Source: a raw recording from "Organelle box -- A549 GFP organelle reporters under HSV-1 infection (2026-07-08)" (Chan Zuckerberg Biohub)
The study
Live A549 human lung adenocarcinoma cells, each well carrying one GFP-tagged organelle marker, were left uninfected or infected with mCherry-tagged herpes simplex virus 1 (HSV-1) at MOI 3 and filmed by spinning-disk confocal. The collection allows one organelle to be compared across conditions; for this marker there are 18 uninfected fields (wells A4, D4) and 32 infected ones (B4, C4).

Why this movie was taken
It is one uninfected control field, well A4, not chosen for what it shows. Top left: GFP-PEX3, a peroxisome marker, as a maximum projection that may not span the cells' whole depth. Top right: label-free phase, reconstructed from brightfield, one plane. Bottom left: the virus's mCherry channel, which fills infected cells, one plane; no virus was added here. Bottom right: Hoechst (DNA), one plane. Seven frames, at 0, 3, 6, 9, 12, 15 and 18 h after virus was added to the infected wells; 0.351 µm per pixel. Cells can move, divide or detach unseen between frames. Fluorescence is shown at fixed contrast with gamma 0.7; the brightest parts can saturate. Bleaching, drift and focus are not corrected. Fields of one well may overlap.

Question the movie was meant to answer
Without infection, do peroxisome distribution and signal, cell shape, cell number or nuclei change over 18 h, and if so, how?

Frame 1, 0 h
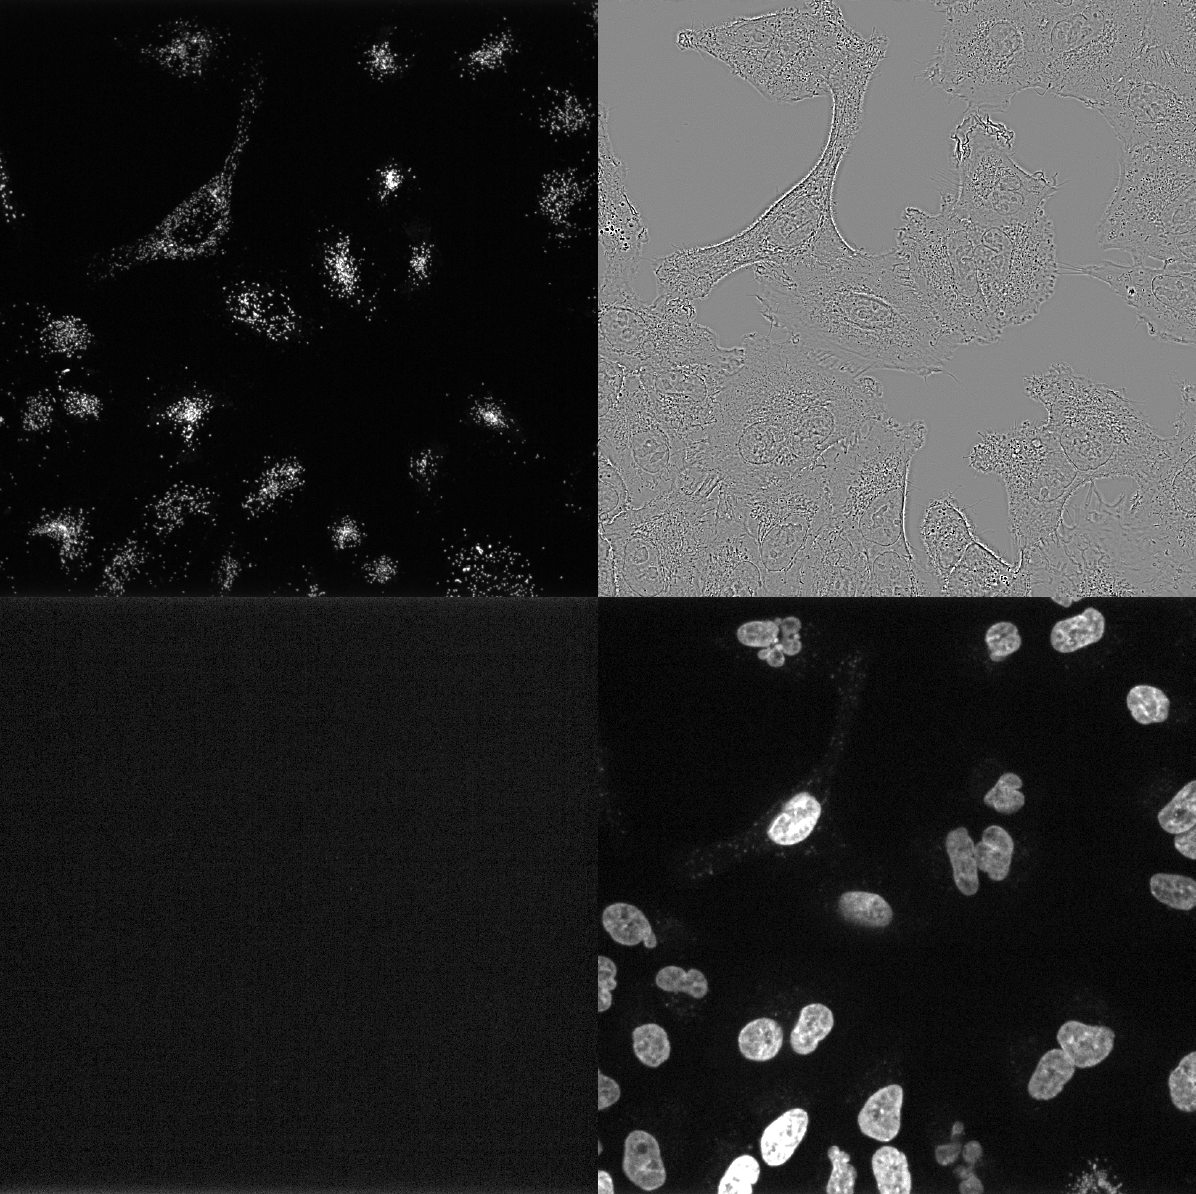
These A549 lung cancer cells are growing as a subconfluent epithelial sheet, and GFP-PEX3 marks their peroxisomes. PEX3 sits in the peroxisomal membrane, where it receives PEX19 carrying new membrane proteins. Peroxisomes oxidise very-long-chain fatty acids, begin ether-lipid synthesis, handle hydrogen peroxide and host antiviral MAVS signalling. They multiply by growth and fission, are removed by pexophagy, and move mainly along microtubules. Because herpesviruses alter peroxisomes in other work, this uninfected field tests what time, growth and imaging do on their own.

At the start the cells look attached and healthy: most are flat and spread, with ruffled free edges facing open gaps. Their peroxisomes are separate puncta, mostly gathered around or over the nucleus, probably near the microtubule-organizing centre. One elongated cell instead carries them into both long processes, so its organelle layout follows its shape. PEX3 signal varies between cells, so each is best compared with itself.

Most nuclei are smooth ovals, and I see no clear mitotic figure. A few are lobed or split into several bodies, yet one such cell remains well spread, which favours past mitotic errors over apoptosis. Close nuclear pairs may be binucleate cells or recent daughters. The mCherry channel shows no infected cell, as expected.

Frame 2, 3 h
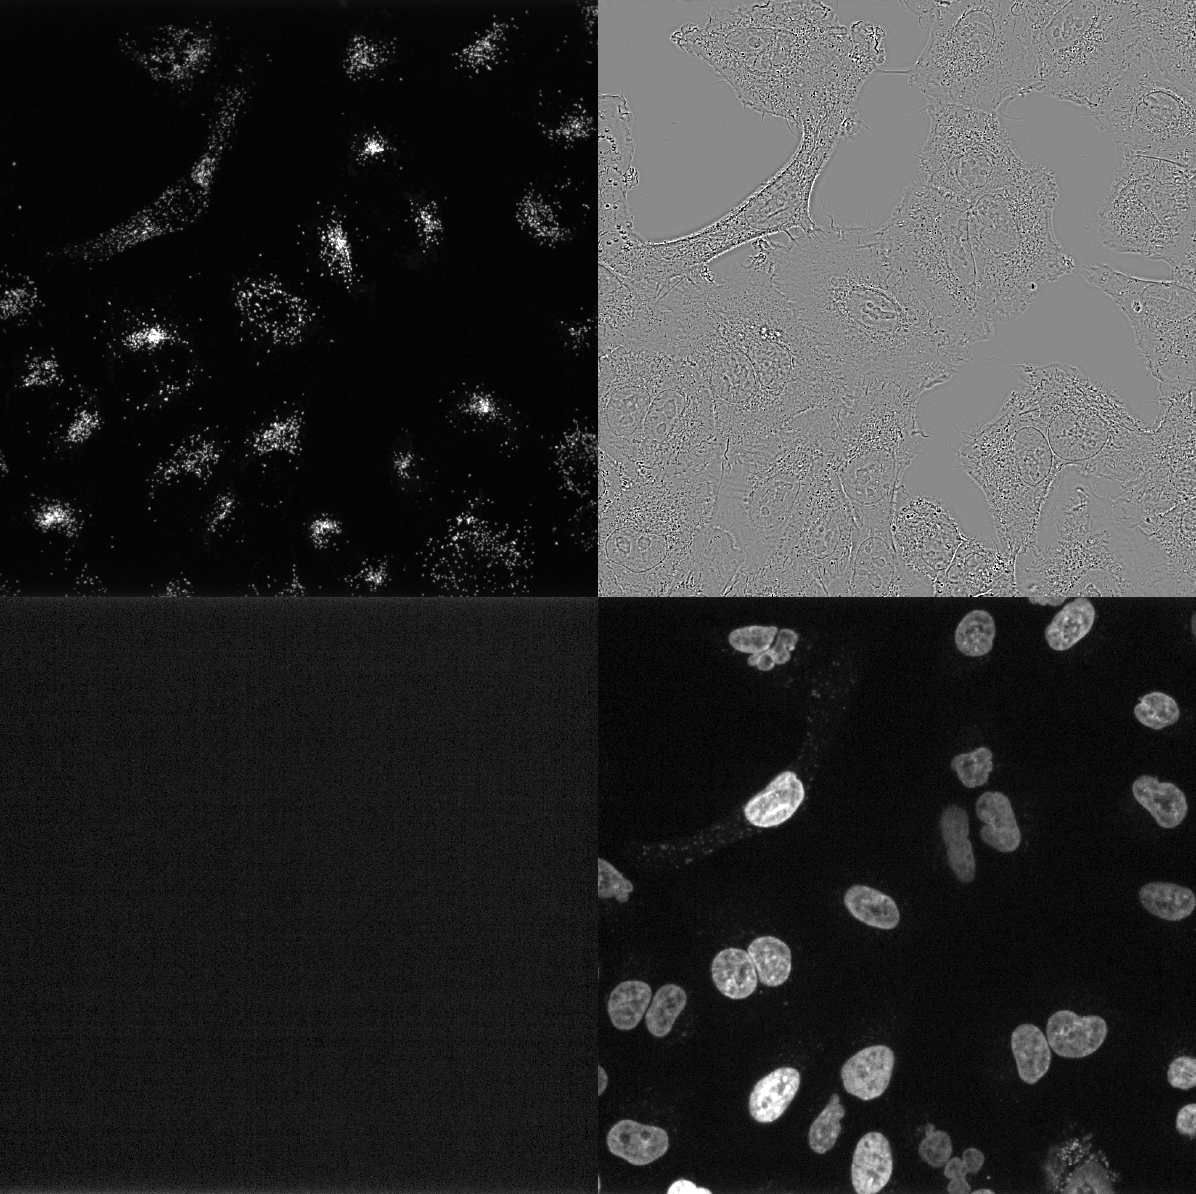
The sheet is migrating and rearranging while its peroxisomes travel with their cells. A cell that faced a gap with a ruffled edge has met the cells above it, and the elongated cell has pushed one process farther toward the neighbouring sheet, probably by actin-driven protrusion. In that cell PEX3 puncta now gather at both ends of the nucleus, where the processes begin. Elsewhere most traceable cells keep their compact or scattered layout and show no consistent PEX3 gain or loss, so peroxisome position tracks cell shape and motility without infection.

One close nuclear pair moved about 26 µm together and now touches, beside one main peroxisome cluster, which favours a binucleate cell. The multi-bodied nucleus in the upper cell persists in a spread cell, further weakening apoptosis. Two small nuclei at the right edge could be new daughters or arrivals; no mitosis was captured. Virus signal remains absent.

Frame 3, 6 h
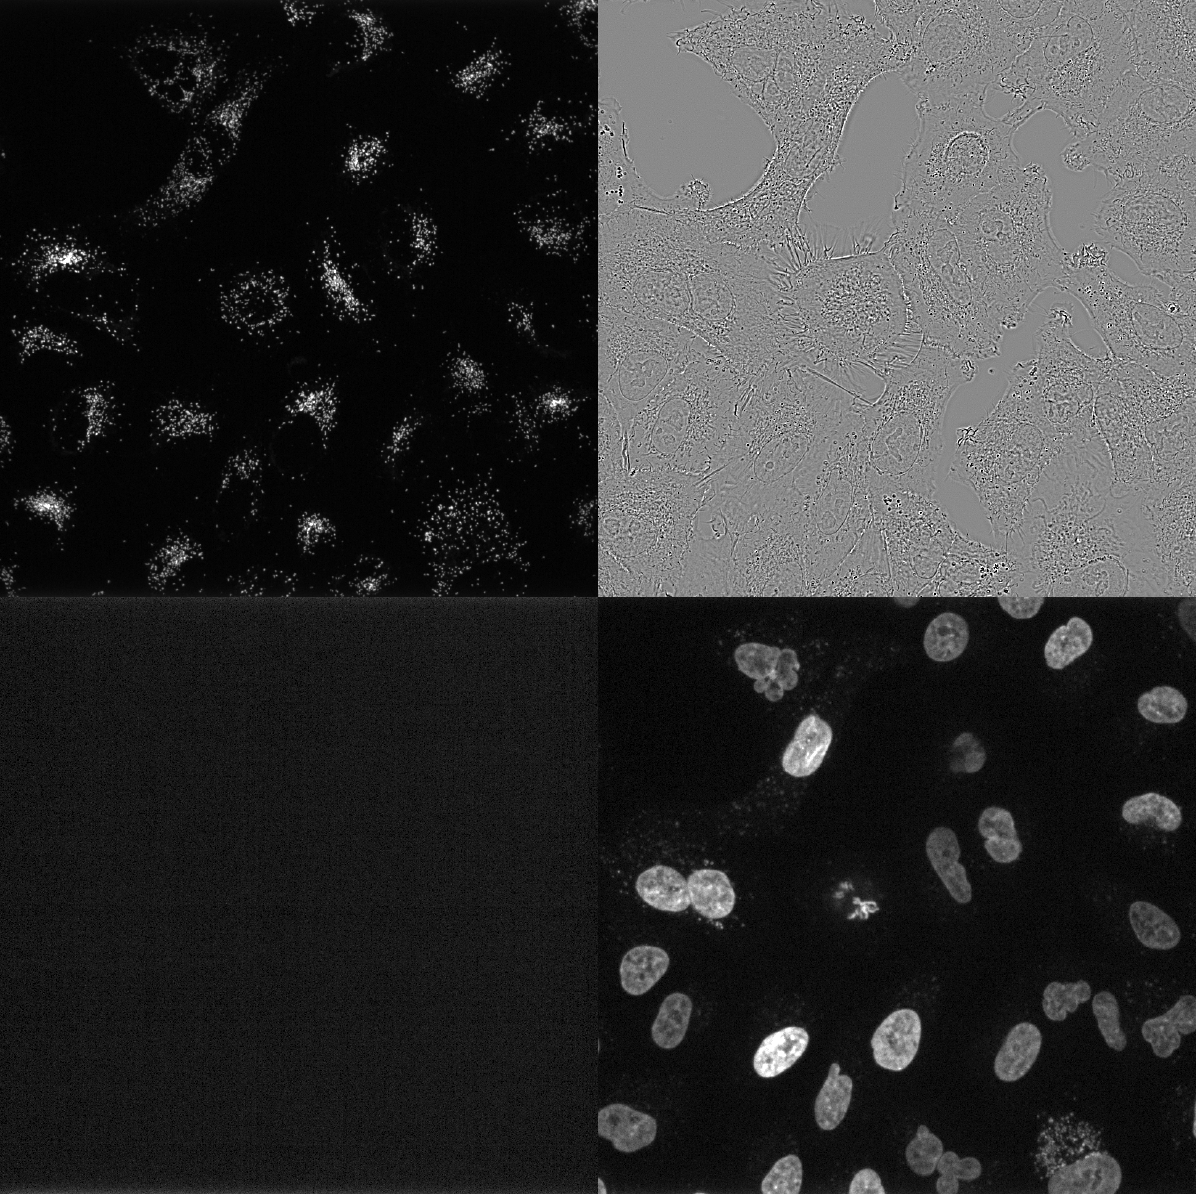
A cell in the middle of the sheet has entered mitosis, showing that this uninfected culture is still cycling. Its oval nucleus has been replaced by condensed, thread-like chromosomes, probably in prometaphase. The cell has pulled in its margins, leaving straight fibres to its neighbours, as expected when adhesions are dismantled for rounding. Its PEX3 puncta, already scattered around the nucleus at 3 h, form a looser ring around the chromosomes, which would help both daughters inherit peroxisomes. In HeLa cells peroxisomes instead cluster at the spindle poles (PMC2633614); no such pair of clusters is visible here. Thread-like chromatin and intact peroxisomes argue against apoptosis; two chromatin patches in one plane cannot show whether alignment is abnormal.

Elsewhere migration continues. The elongated cell has shortened and moved toward the multi-bodied cell, and its peroxisomes have withdrawn from the distal process. The touching nuclear pair travelled about 35 µm farther, again with one main PEX3 cluster, strengthening the binucleate reading. Cells also crowd into the right-hand gap, where two small, dim nuclei now lie side by side, either arrivals or daughters of an unseen division. PEX3 signal shows no consistent change, and virus signal remains absent.

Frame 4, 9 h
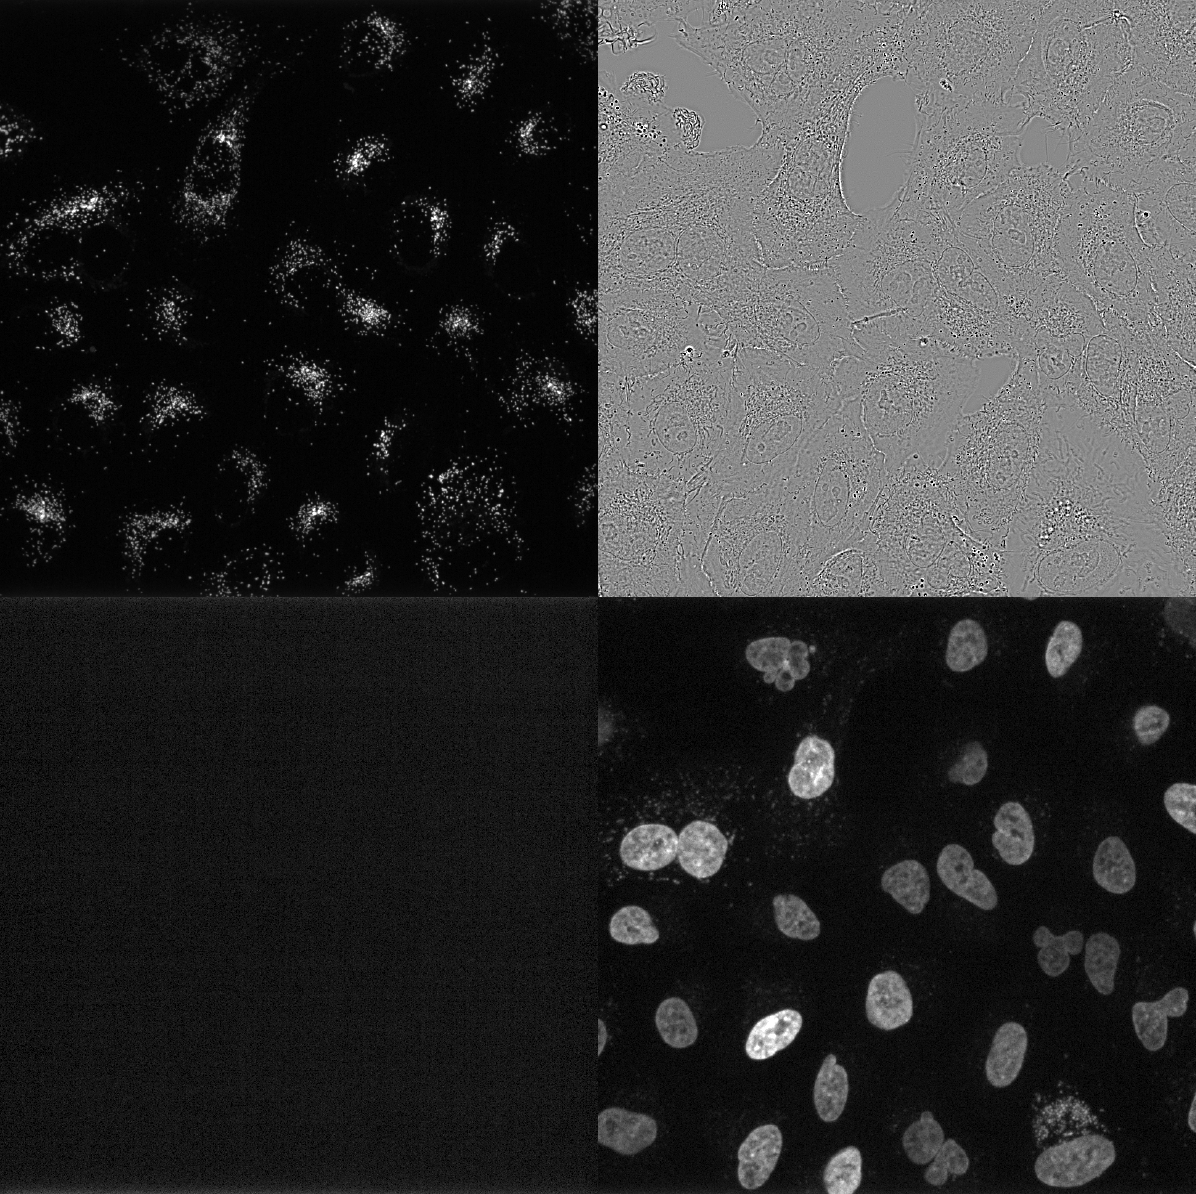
The dividing cell has most likely completed mitosis, and both presumed daughters have re-entered interphase and spread back into the sheet. Two smooth, single nuclei with decondensed chromatin now flank the site of the prometaphase chromosomes, about 40 µm apart, and neighbouring nuclei can account for neither. No stray chromatin is visible beside them, so the two earlier patches did not lead to obvious missegregation. Each daughter has PEX3 puncta: one a small juxtanuclear cluster, the other a looser arc, probably as interphase microtubules re-form. Both therefore inherited peroxisomes, though equal shares cannot be judged.

Migration keeps closing the gaps below the elongated cell and on the right; open substrate has shrunk from about 9% of the field to 3% since 6 h. The elongated cell has lost its lower process, and its peroxisomes now surround the nucleus. The paired nuclei again moved together, beneath one continuous PEX3 band, as expected for a binucleate cell. Multi-lobed nuclei persist in spread cells. PEX3 signal shows no consistent trend, and virus signal remains absent.

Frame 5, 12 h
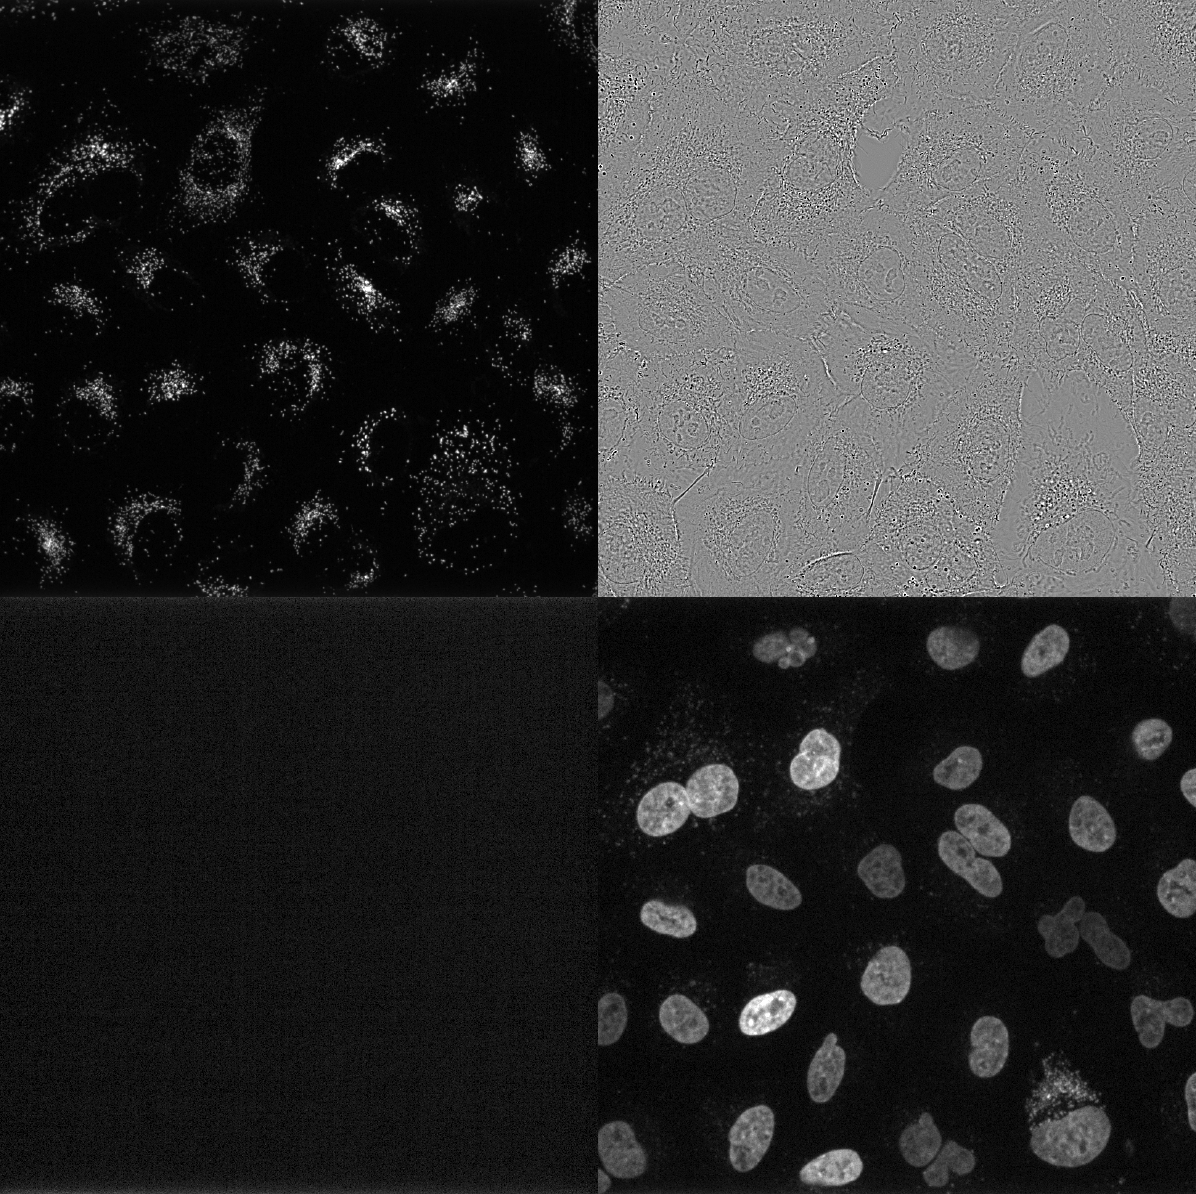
The sheet has closed nearly all its gaps: open substrate has fallen from about 3% of the field to under 1%, and the one clear opening left is a small heart-shaped hole beside the once-elongated cell. The binucleate cell travels about 17 µm into the former upper-left gap, nuclei still touching, with its PEX3 puncta in an arc mainly ahead of them. The large granular cell keeps a very thin lamella spread ahead of its nucleus and organelles, bounded by thicker neighbours. This area could pass for a gap, but it has fine cytoplasmic texture and scattered PEX3 puncta, which bare substrate lacks.

Peroxisomes reorganise without a shared direction: one mid-sheet cluster loosens into a crescent around its nucleus, while another cell's compacts. Total PEX3 signal per nucleus again shows no consistent change. Two central nuclei have come together with separate PEX3 clusters, so proximity alone does not indicate binucleation.

The granular cell's extranuclear Hoechst puncta fill the same cytoplasm as coarse phase granules but do not match its PEX3 puncta, suggesting dye-loaded lysosomes or autofluorescent storage bodies rather than fragmented chromatin. Fainter puncta also surround the paired nuclei, so this is not unique to one cell. Lobed nuclei persist, no new mitosis is visible, and virus signal remains absent.

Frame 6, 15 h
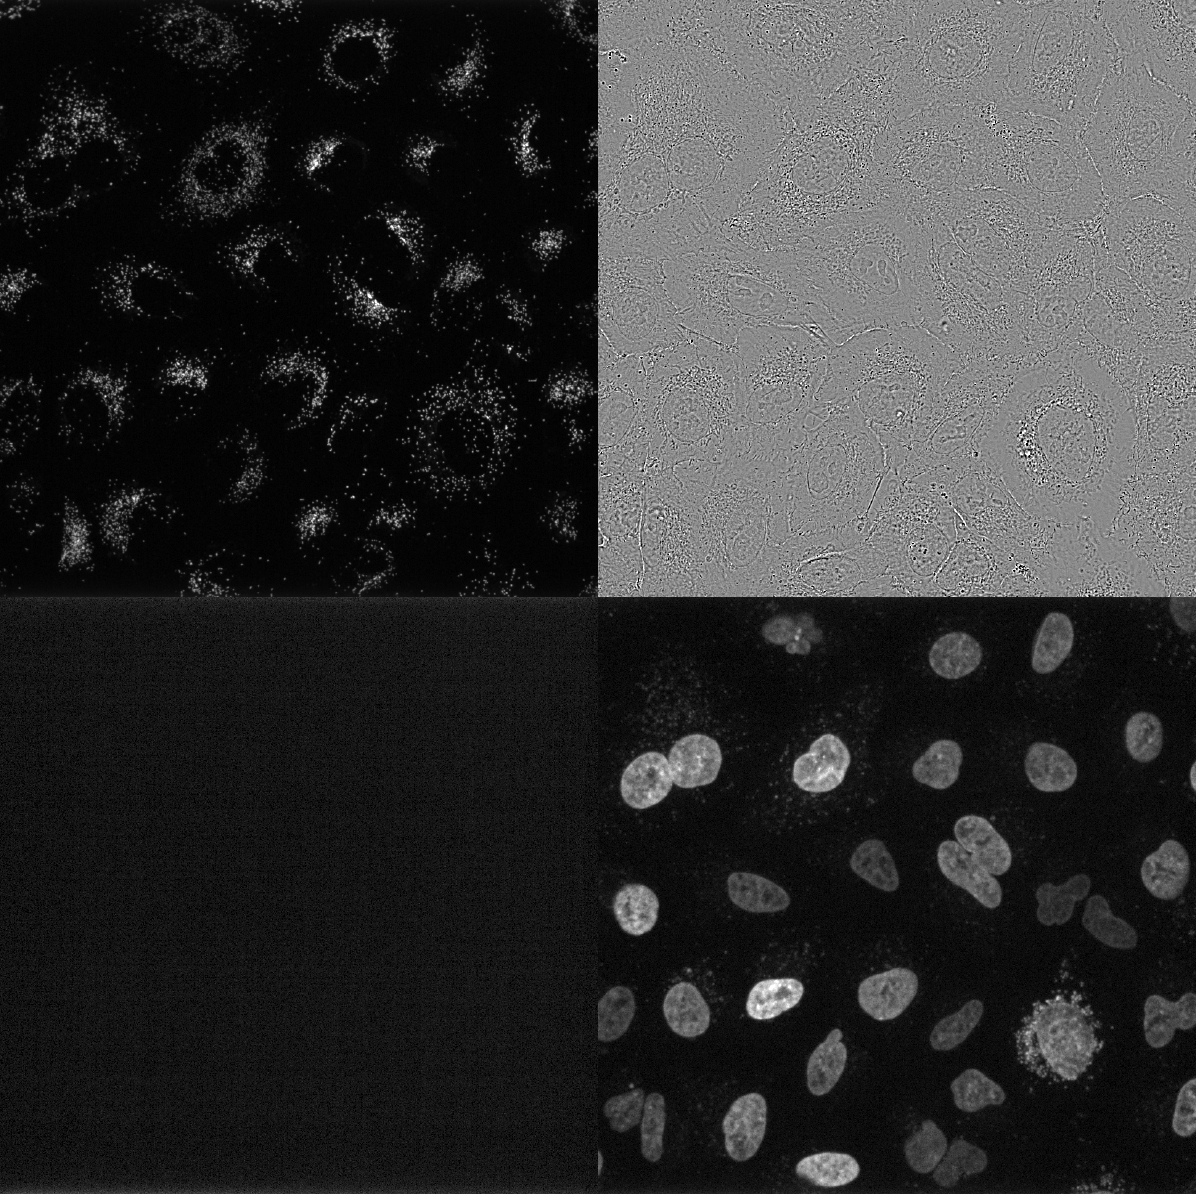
The sheet is now confluent: the heart-shaped opening beside the once-elongated cell has closed, and no open substrate remains. The large granular cell's nucleus has moved about 34 µm forward into the thin lamella it already held, and the cell now has a rounder outline with smooth lamella on most sides. Its PEX3 puncta, mostly ahead of the nucleus at 12 h, now encircle it. The coarse phase granules and Hoechst puncta rearrange together around an intact nucleus, which strengthens the lysosome or storage-body reading over chromatin fragmentation. A second granule-laden cell appears at the bottom edge.

Just left of the granular cell, one nucleus has probably become two through an unseen mitosis. Two smaller nuclei lie about 23 µm apart, each with its own PEX3 puncta, although an arrival remains possible. A second new pair near the lower-left edge could be daughters or an entrant; one has a dense PEX3 cluster and the other few puncta.

Elsewhere, one upper cell's PEX3 cap has opened into a perinuclear ring, while the two crowded central nuclei keep separate clusters. Single PEX3 puncta are slightly dimmer than at 12 h, while total signal per nucleus is unchanged. Virus signal remains absent.

